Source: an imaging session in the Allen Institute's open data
# Visual cortex in a mouse that sprinted, rested and only then went to work

This mouse had been trained to lick when a picture changed. For fifty minutes it hardly did so. It sprinted, paused, sank into long rests and sprinted again, while the same eight photographs flashed beside it. Then, with ten minutes left, it began to perform. Its wandering partly pulled apart three things that usually travel together: moving, being aroused and doing the task.

The excitatory neurons of its visual cortex treated the three differently. Running made the primary visual cortex respond two to four times more strongly, and the boost vanished within one flash of stopping, although the pupil stayed wide. A small group of superficial cells did the opposite. Each fired just after one particular picture disappeared, and did so almost only while the mouse stood still. When the mouse finally went to work, the primary area gained no further boost.

## The circuit and the experiment

The primary visual cortex (V1) receives signals from the eye through the thalamus. These arrive mainly in layer 4 and pass up to layers 2 and 3, whose excitatory cells project to higher areas such as the neighbouring lateromedial area (LM). Local inhibitory neurons and inputs that report the animal's state regulate each stage.

In this Allen Institute session, a calcium indicator reported the activity of 707 excitatory neurons in one adult male mouse, about eleven times a second. There were 520 in V1 and 187 in LM, at four depths in each, near 75, 150, 225 and 300 micrometres. The upper three probably sample layers 2 and 3, and the deepest probably lies in or near layer 4. Unless stated otherwise, a response here is the summed size of calcium events, an indirect measure of firing. Ranges in brackets are 95% intervals within this session.

The mouse was head-fixed on a running disc. A photograph appeared for a quarter of a second every three quarters of a second, with grey in between, and repeated until another replaced it. Licking just after a change earned water, and licking too early postponed the change. Five free rewards opened the task. The images were familiar from 24 earlier sessions.

The basic responses were sparse. Some 42% of cells distinguished among the images, and for a typical such cell the second-best image was a third as effective as the best. Just 55 cells supplied half of all activity around the flashes. Only about ten cells increased their activity when a flash was left out, an event known to engage certain inhibitory neurons (Garrett et al., 2020). The quiet cells were not necessarily blind: of 266 with no detectable response to the photographs, 130 responded reliably to a film shown afterwards.

## An hour with one turning point

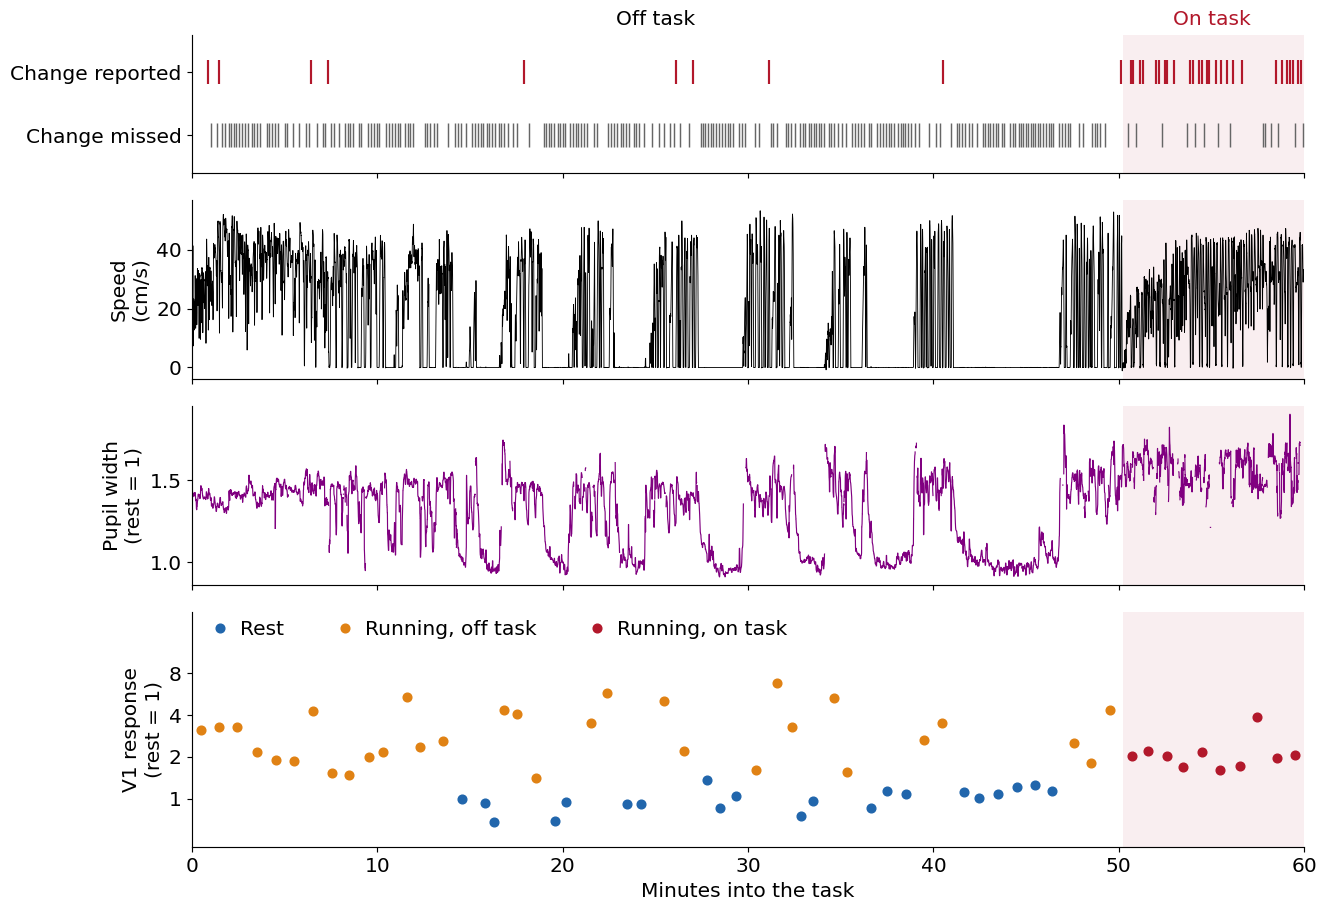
The mouse reported 10 of 240 changes in the first fifty minutes, and four of those contacts came too early to be reactions. In the last ten minutes it reported 27 of 41, with a median delay of 0.45 seconds, while starting to lick on about 9% of repeated flashes. The turn followed a reward that was apparently won by accident, since the mouse was already touching the spout 0.06 seconds after that change. Whether the reward caused the turn is unknown, because earlier rewards had no such effect. Before it, 89% of spout contacts came during running, and these may not have been true licks. Afterwards only 6% did, because the mouse now stopped to lick.

The middle of the hour held bouts of sprinting separated by seven long rests of one to six minutes. Three states recurred. In *rest*, the mouse had been still for more than 15 seconds and its pupil was small. In a *pause*, it was still but had moved within the last eight seconds, and its pupil was 35% wider than at rest. In *running*, the pupil was 48% wider. Pauses therefore offered most of the outward arousal of running without the locomotion.

## V1's amplification follows the legs

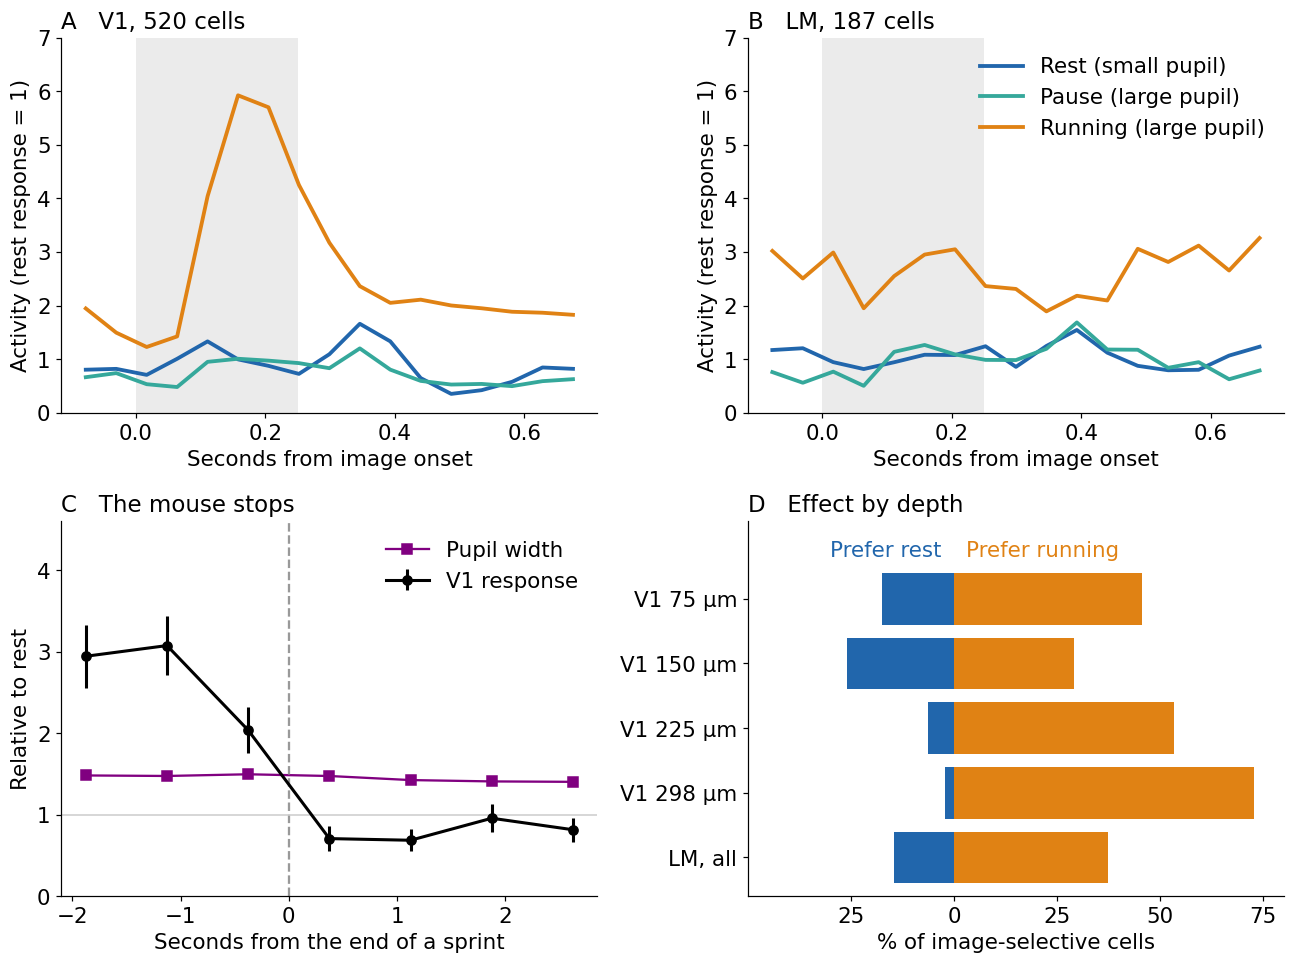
Between minutes 10 and 50, V1 responded to a repeated image 4.0 times more strongly during running than at rest (3.5 to 4.7). During pauses it responded 0.87 times as strongly as at rest (0.72 to 1.03). A wide pupil alone brought no amplification (panel A; grey shading marks the image).

The ends of 66 sprints show how quickly the circuit switched (panel C). A second or two before the stop, V1 responded at three times its resting level, and the response began to fall as the mouse slowed. On the first flash after the stop it was 0.7 times the resting level, while the pupil had narrowed by less than 2%.

The difference between running and rest appeared around each of the seven long rests, so slow drift cannot explain it. It remained threefold without the five most active cells. The eye shifted sideways during running, which may contribute, but V1 still responded 2.6 times more strongly when eye position was similar.

The boost had no single size. The median V1 cell gained 2.3-fold, and the population's gain ranged from 1.5-fold to sevenfold depending on the picture. In the steadier running of the first ten minutes, responses were only 2.3 times the resting level. The boost did not grow with speed, and was larger at 10 to 25 centimetres per second than in fast running.

That running amplifies mouse V1 is well established (Niell and Stryker, 2010). One proposed route has acetylcholine excite VIP interneurons, which suppress other inhibitory cells and so release the excitatory ones (Fu et al., 2014). That account is disputed, because several inhibitory classes all become more active when a running mouse views a stimulus (Pakan et al., 2016). Whatever the route, the signal in this mouse followed the legs to within about a second. A fast input tied to movement fits better than the slow arousal that the pupil reports.

## The boost depends on depth and area

Running acted most uniformly on the deeper V1 cells (panel D). At 298 micrometres, 32 of 44 image-selective cells responded significantly more during running and one responded less. At 225 micrometres the counts were 33 and 4, out of 62. The median selective cell at these depths gained six- to sevenfold.

At 150 micrometres the population split. Of 69 selective cells, 20 preferred running and 18 preferred rest, where chance would give about two of each, and the median cell gained nothing. The shallowest cells fell in between, with 21 of 46 preferring running and 8 preferring rest. The gradient is therefore uneven, and each depth is represented by a single field of view.

LM did not simply inherit V1's amplification. Its activity during flashes rose 2.4-fold with running, but both areas gained about that much during the grey intervals, and only V1 added a large peak during the flash (panels A and B). The jump in fluorescence caused by the flash itself grew about 1.9-fold in LM, against 4.0-fold in V1. During fast running alone, responses rose 1.3-fold in LM and 3.3-fold in V1. LM's fields differed widely, however: the deepest gained 1.4-fold, while the 34 cells at 150 micrometres together gained sixfold.

Running is known to alter responses already in the visual thalamus (Aydın et al., 2018). A plausible reading is that the boost here enters with the ascending input, and that inhibition in the upper layers and in LM then absorbs part of it. No thalamic or inhibitory cells were recorded, so this remains a guess.

## Some superficial cells fire after a picture ends, and fall silent in running

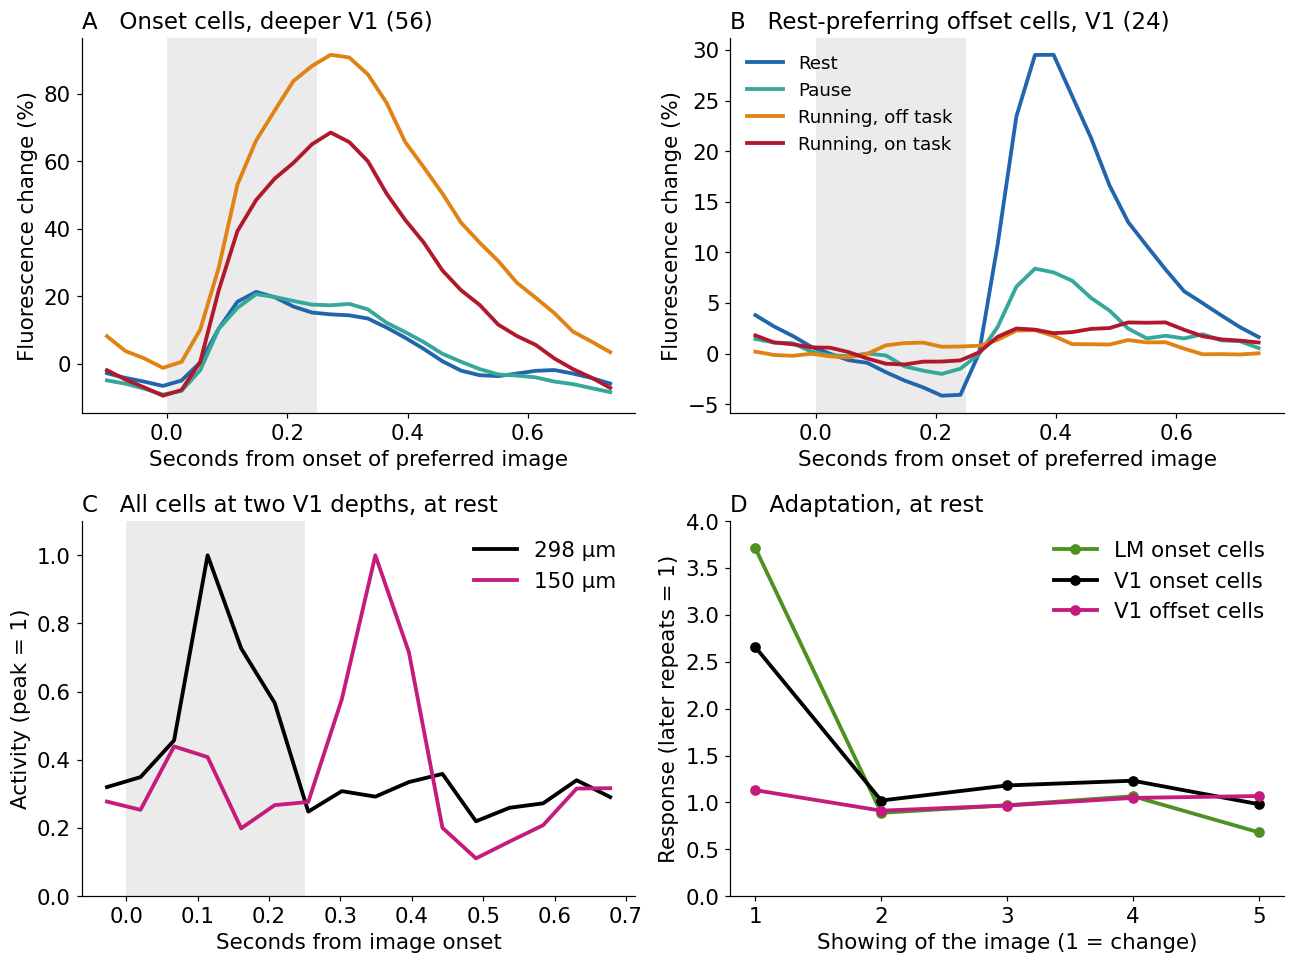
Cells divided the flash between them in time. Onset cells, at least twice as active during the image as just after it, typically peaked 0.17 seconds after it appeared. Offset cells, with the opposite bias, peaked at 0.39 seconds, or about 0.14 seconds after it vanished. Among V1's 221 selective cells, 101 were onset cells and 88 were offset cells.

Offset cells made up 59% of the selective cells at 150 micrometres, against 25% in the two deeper fields. At rest, the population at 298 micrometres was most active while the picture was on the screen, and the population at 150 micrometres was most active after it had gone (panel C).

Most of the V1 cells that preferred rest were of this kind. Twenty-four offset cells did so, 22 of them at the two shallowest depths, compared with only three onset cells. The 24 were highly specific. In a typical one, a single image accounted for 79% of its offset activity, and different cells chose different images. They stayed quiet when a flash was omitted, so they were not merely keeping time.

Their response fell to 22% of its resting size in pauses and to less than a tenth in running (panel B shows their fluorescence). It was also below a tenth during running in the first and last ten minutes, which played no part in identifying their preference for rest. Unlike the deeper onset cells (panel A), they distinguished a brief pause from real rest. Between 8 and 30 seconds after a stop they had regained only a third of their response, and the remainder returned later, once the pupil was small. They may therefore follow arousal as well as movement.

These cells had not simply slipped out of focus. Their baseline brightness was unchanged in running, and they still produced large calcium signals at other moments. Their silence also held with eye position matched, and after subtracting the glow of the surrounding tissue. Nor was it a rule for all offset cells, since 35 of the 88 preferred running.

One possible mechanism is rebound: a particular image inhibits the cell, which fires on release, provided the network is in its resting state. Another is that the image's removal supplies just the local brightening or darkening that the cell prefers. Familiar stimuli can also set V1 oscillating at about five cycles per second (Gao et al., 2021), and a second cycle would fall near this time. Because every flash lasted equally long, a true offset response cannot be separated from a late response to the onset.

## At rest, onset cells adapt while V1's offset cells barely do

At rest, V1's onset cells responded 2.7 times more strongly to the first showing of their preferred image than to its later repeats (2.1 to 3.3). LM's onset cells responded 3.7 times more strongly, although their lead over V1 came from a few very active cells. Essentially all of the decline occurred by the second showing (panel D of the figure above). The mouse reported none of these changes, so the enhancement needs neither licking nor reward.

During running the ratio was 1.9 in V1 and 3.9 in LM, and V1's decline stretched over several flashes. In this state LM clearly emphasised change more than V1. One omitted flash allowed partial recovery, raising V1's next response during running by about 40%.

V1's offset cells behaved differently at rest, when their ratio of first to later showings was 1.1 (0.8 to 1.4). They kept reporting which picture had just been shown after the onset cells had faded. In running their ratio was about 1.5, closer to that of the onset cells. LM's offset cells adapted about twofold, but five cells supplied nearly all of that response at rest. Adaptation did not accumulate over the session: V1's resting responses were 25% larger in the later rests than in the earlier ones, and LM's were unchanged.

Synapses that weaken with use and recover over seconds could produce the onset cells' pattern, and models built on them reproduce both neural activity and mouse errors in this task (Hu et al., 2021). Passing through more such synapses could explain LM's stronger adaptation. The steady offset cells may be driven by another route, or their excitation and inhibition may weaken together.

## The cortex carried the picture while the mouse ignored it

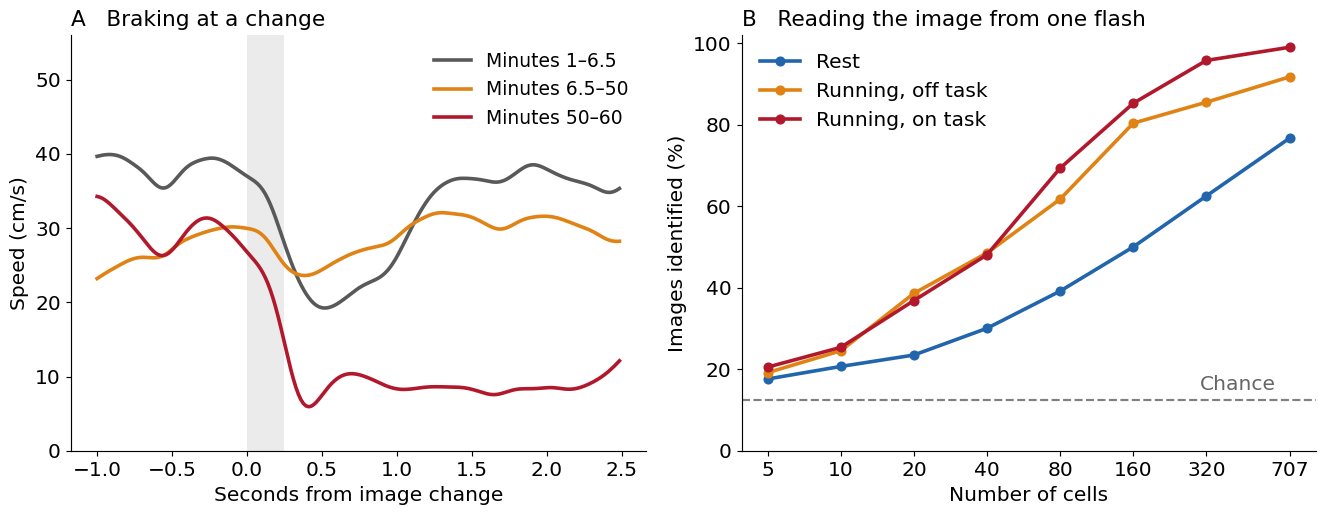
A simple weighted sum of the cells' fluorescence could identify which of the eight images was on the screen, from a single flash it had not been trained on (panel B). With all 707 cells it was right 77% of the time at rest, 92% during off-task running and 99% on task, against 12.5% by chance. Reaching about 50% took 40 randomly chosen cells during running and 160 at rest. The same cells also revealed whether the mouse was running or resting, with 65% accuracy from 40 cells and 89% from all.

Running helped V1 more than LM. With 100 cells drawn from the same mix of depths, both areas identified about 45% of images at rest. During running V1 reached 77% and LM 66%.

Despite the cells that switched on and off, running did not replace the resting code. A readout trained at rest identified 95% of images during running. One trained during running identified only 40% at rest, but about 65% once allowance was made for each cell's different activity level in the two states. Running seems to add strong responders to a core that is present in both.

Even the resting cortex was well informed. It identified 96% of newly changed images. The faint glow around the cells, which pools dendrites, incoming axons and out-of-focus neurons, identified 95% of all resting flashes. The tissue thus held more about the picture than the readout of cell bodies recovered, and the failure to perform probably lay in how the signal was used beyond these areas.

The legs also betrayed some seeing without reporting (panel A). In roughly the first six minutes, the running mouse halved its speed after 13 of 28 changes, against 3% of repeats, yet ten of those 13 brought no timely lick. In the long middle stretch it halved its speed about equally often after changes and repeats, 20% against 17%.

## Going to work brought V1 no extra boost

Once the mouse was on task, V1's response to repeated images during running fell to 0.61 of its off-task running average (0.48 to 0.69), and was lower even at matched speeds. The pupil, when it could be measured, was at its widest of the hour, which again separates pupil size from amplification. LM as a whole fell to 0.73, although its deepest cells gained a third.

Much of V1's drop, however, reflects the unusually strong responses during the mid-session sprints. Compared with the steadier off-task running of minutes 3 to 10, the on-task response was 0.92 times as large (0.73 to 1.18). V1 could therefore be almost this quiet in a running mouse that was not performing.

V1's responses to changes fell less than those to repeats, to 0.81 of the off-task average, so the ratio of change to repeat across all V1 cells rose from 1.9 to 2.6. That sharper contrast did not consistently make single changes easier to detect. The population's change signal ranked a change above a repeat 88% of the time on task, compared with 94% during off-task running and 83% at rest, whereas a plain sum of all activity slightly favoured the on-task period. Changes missed on task were signalled about as well as the rest. V1 did respond more on hits than on misses, but the mouse tended to miss particular images, and allowing for this left the difference inconclusive.

Engagement might recruit inhibition that holds down responses to predictable repeats, but this session cannot show it. The turn happened once, and it coincided with drinking and a different style of running. By then V1's fluorescence had also faded by 4 to 13%.

What recurred throughout the hour was the effect of movement. In this one mouse, sprints turned up the deeper V1 cells that announce a picture's arrival, and long rests brought back a set of superficial cells that fire just after it has gone. The picture's identity was available in both states, whether or not the animal made use of it.

